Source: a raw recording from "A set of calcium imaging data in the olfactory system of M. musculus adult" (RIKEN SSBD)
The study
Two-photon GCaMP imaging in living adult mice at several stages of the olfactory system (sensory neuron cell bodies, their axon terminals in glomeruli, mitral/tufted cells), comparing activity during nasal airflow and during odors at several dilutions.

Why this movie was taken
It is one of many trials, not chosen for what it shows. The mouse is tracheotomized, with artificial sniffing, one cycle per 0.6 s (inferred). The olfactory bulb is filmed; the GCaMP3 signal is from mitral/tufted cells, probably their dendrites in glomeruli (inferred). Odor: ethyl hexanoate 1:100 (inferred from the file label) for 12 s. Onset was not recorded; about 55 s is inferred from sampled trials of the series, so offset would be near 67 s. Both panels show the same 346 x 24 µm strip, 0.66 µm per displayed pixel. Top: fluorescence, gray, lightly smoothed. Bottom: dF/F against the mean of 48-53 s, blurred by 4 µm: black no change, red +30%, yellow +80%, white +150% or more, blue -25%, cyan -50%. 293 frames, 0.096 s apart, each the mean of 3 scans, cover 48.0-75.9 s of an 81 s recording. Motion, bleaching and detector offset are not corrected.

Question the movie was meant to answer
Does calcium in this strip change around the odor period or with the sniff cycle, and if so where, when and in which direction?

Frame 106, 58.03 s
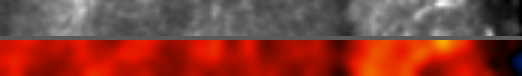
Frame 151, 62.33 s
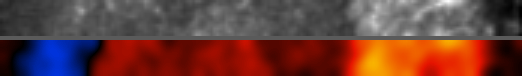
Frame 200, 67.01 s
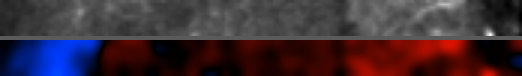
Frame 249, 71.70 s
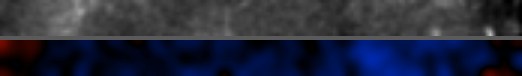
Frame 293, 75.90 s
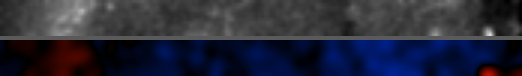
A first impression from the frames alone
Airflow response returns at a different sniff phase after odor. Notes measured that the smoother patch's airflow peaks return about 0.25 s earlier (or 0.35 s later) in the 0.6 s cycle and keep that phase to the end. The sheets show positive signal in this patch at 71.89, 74.28 and 75.04 s but cannot by themselves establish phase. Established: glomeruli differ in sniff timing, and inhibition can delay or advance firing. Inference: a shift of nearly half a cycle could mean that the drive changed source, for example from airflow-excited sensory axons to sniff-locked release from inhibition. It would be a history effect in which one odor retimes the circuit's response to plain air.

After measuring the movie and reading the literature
One bulb patch pulses off-beat after odor
In both trials examined, one patch of a mouse olfactory bulb still pulsed with each artificial sniff after a 12-second odor, but in 9 of 9 measured cycles per trial its peaks fell almost half a cycle from their pre-odor time, while three neighbouring patches shifted by 0.05 s or less; the cause is untested.

The tests that would settle the cause could not be run: there is no airflow trace, odor-free trial, measure of odor clearance or sensory-terminal movie. What follows concerns one patch, probably one glomerulus, in two trials of one odor.

Before odor, the strip pulses with the 0.6 s artificial sniff, most strongly in the left patch, at 16% dF/F. Ethyl hexanoate excites this patch sharply; within about five seconds its calcium falls below baseline and its rhythm nearly vanishes. After odor it recovers slowly, and the rhythm returns at another time in the cycle, as the first reader said. The shift is -0.246 s (or +0.354 s) here and -0.226 s in the other movie. In 9 of 9 post-odor cycles per trial the peak lies more than 0.15 s from its old phase, against 0 of 9 for each of three neighbours in the same frames. The pump therefore did not change. The nearest neighbour does move slightly, by 0.04-0.05 s.

Averaging and analysis did not make the shift: simulated fixed-phase rhythms on the patch's own slow trend, averaged like the real scans, never reached it (0 of 500). Image motion is about a tenth of a pixel.

The first reader's timing needs correction. The phase has already moved in the first seconds of odor (4 of 4, then 14 of 14 cycles, both trials), and after odor it lies about 0.1 s further on. Whether it then drifts back is unproven (p 0.07 and 0.08). It stays shifted while the patch's mean calcium is above baseline, so it is not merely a mark of suppression.

The best explanation, inferred, is a changed balance between sniff-locked excitation and an opposed component such as release from inhibition. Two neighbours lose about half their airflow amplitude after odor, which fits; the third keeps 69% and 92%, which does not support a general loss. The two-component sum fits by construction and needs large cancelling terms. Residual odor is the strongest rival: in the second trial one neighbour stays active for several seconds after offset, although the left patch is still shifted once that neighbour is back at baseline. Retimed sensory axons or a switch between mitral and tufted dendrites also remain open.

The nearest paper opened reports mitral cells firing about 60 ms earlier during odor (PMC7378796); reversal of respiratory potentials with excitability is also known (PMC3432043). What is left as new is a larger, patch-specific shift that outlasts the odor. The probable source, Iwata and colleagues 2017, could not be opened and may plot it.

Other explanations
1. RESIDUAL ODOR, or lingering odor-evoked activity, in a very sensitive patch. For: L fires hardest at onset, desensitises below baseline, then overshoots; in movie 18 M2 stays above baseline after odor (+18% at 68-69 s, +7% at 70.5-72 s, near zero by 73 s). Against: M1 and R are below baseline after 68 s in both trials, and in the main movie so is M2; L stays shifted at 73-76 s, when M2 is back at baseline; its phase then differs by about 0.1 s from its phase during odor. No odor-clearance measurement exists. About 30%.

2. PERIPHERAL RETIMING: adapted sensory axons of this glomerulus themselves change phase. For: uniform across the patch. Against: M1 and R lose airflow amplitude without a comparable shift. Needs terminal imaging. About 15%.

3. CHANGE OF CELL CLASS (mitral versus tufted dendrites). Fits a near half-cycle jump; dendrites are not resolved. About 10%.

4. PUMP PHASE OR PERIOD CHANGE: rejected; neighbours in the same frames are more than 0.15 s off in 0 of 9 cycles each, both trials.

5. MOTION, AVERAGING, TREND OR FIT ARTEFACT: under 3%. Sniff-locked motion about 0.1 px; simulations negative.

6. SPONTANEOUS PHASE WANDERING: about 3%; pre-odor phase is steady for 7 s, but there are no blanks of equal length.

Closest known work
NEAREST OPENED: PMC7378796. During excitatory odor responses, putative mitral cells in anesthetized mice fire earlier (about 269 to 207 ms after inhalation; 21 cell-odor pairs), putative tufted cells do not. Same: odor shifts sniff phase of bulb output, attributed to inhibition. Differs: about 60 ms, during odor, single cells. Left as new: a shift of about 0.24 s (or 0.36 s the other way) of a whole patch that outlasts the odor.
- PMC3432043, opened: respiration-locked potentials can be positive or negative, and changed excitability unmasks silent ones; a mechanism for reversal, not an odor aftereffect.
- PMC5719977, opened: history-dependent mitral responses to odors on a background; amplitude, not sniff phase, in the passages read.
- PMC5179112, opened: respiration-driven excitation then inhibition, and net shifts across the cycle; no lasting aftereffect in the passages read.
- PMC8059884, opened: suppressed mitral/tufted calcium is matched by suppressed glutamate input, which favours a peripheral or presynaptic rival.
- PMC6397952, PMC3610170, opened: concentration history in spike count; offset responses from sniff bursts. No retiming to air in the passages read.
- PMC13116878, opened: cites Iwata 2017 for airflow responses in about 50% of glomeruli (sensory axons) and 80% (mitral dendrites).
- PMC4585128, abstract only: habituation after 30 s odor reflects reduced peripheral input; amplitude.

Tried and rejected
Pump phase or period change (neighbours hold phase). Motion (the first attempt, a check, failed on a library argument). Display gamma, ROI and window choice. Saturation (0.05%) and repeated frames (none). Mixed phases within the patch (uniform map). Restriction to the suppressed state (shift persists above baseline).

AVERAGING AND EXCERPTING: three scans per frame, L's slow trend and the detrending, simulated with a fixed phase, gave a largest shift of 0.018 s in the post window and 0.042 s at onset and during odor, against about 0.23-0.26 observed. The early window of movie 18 is less secure (simulated extremes to 0.16 s). The strip excerpt could hide what surrounds L; the time excerpt ends at 75.9 s, so recovery is unseen.

Withdrawn: my earlier claim of a significant slow drift back (p 0.07 and 0.08). Weakened: general loss of airflow drive (M2 keeps 0.69 and 0.92). Ten searches found no report of post-odor retiming to air.

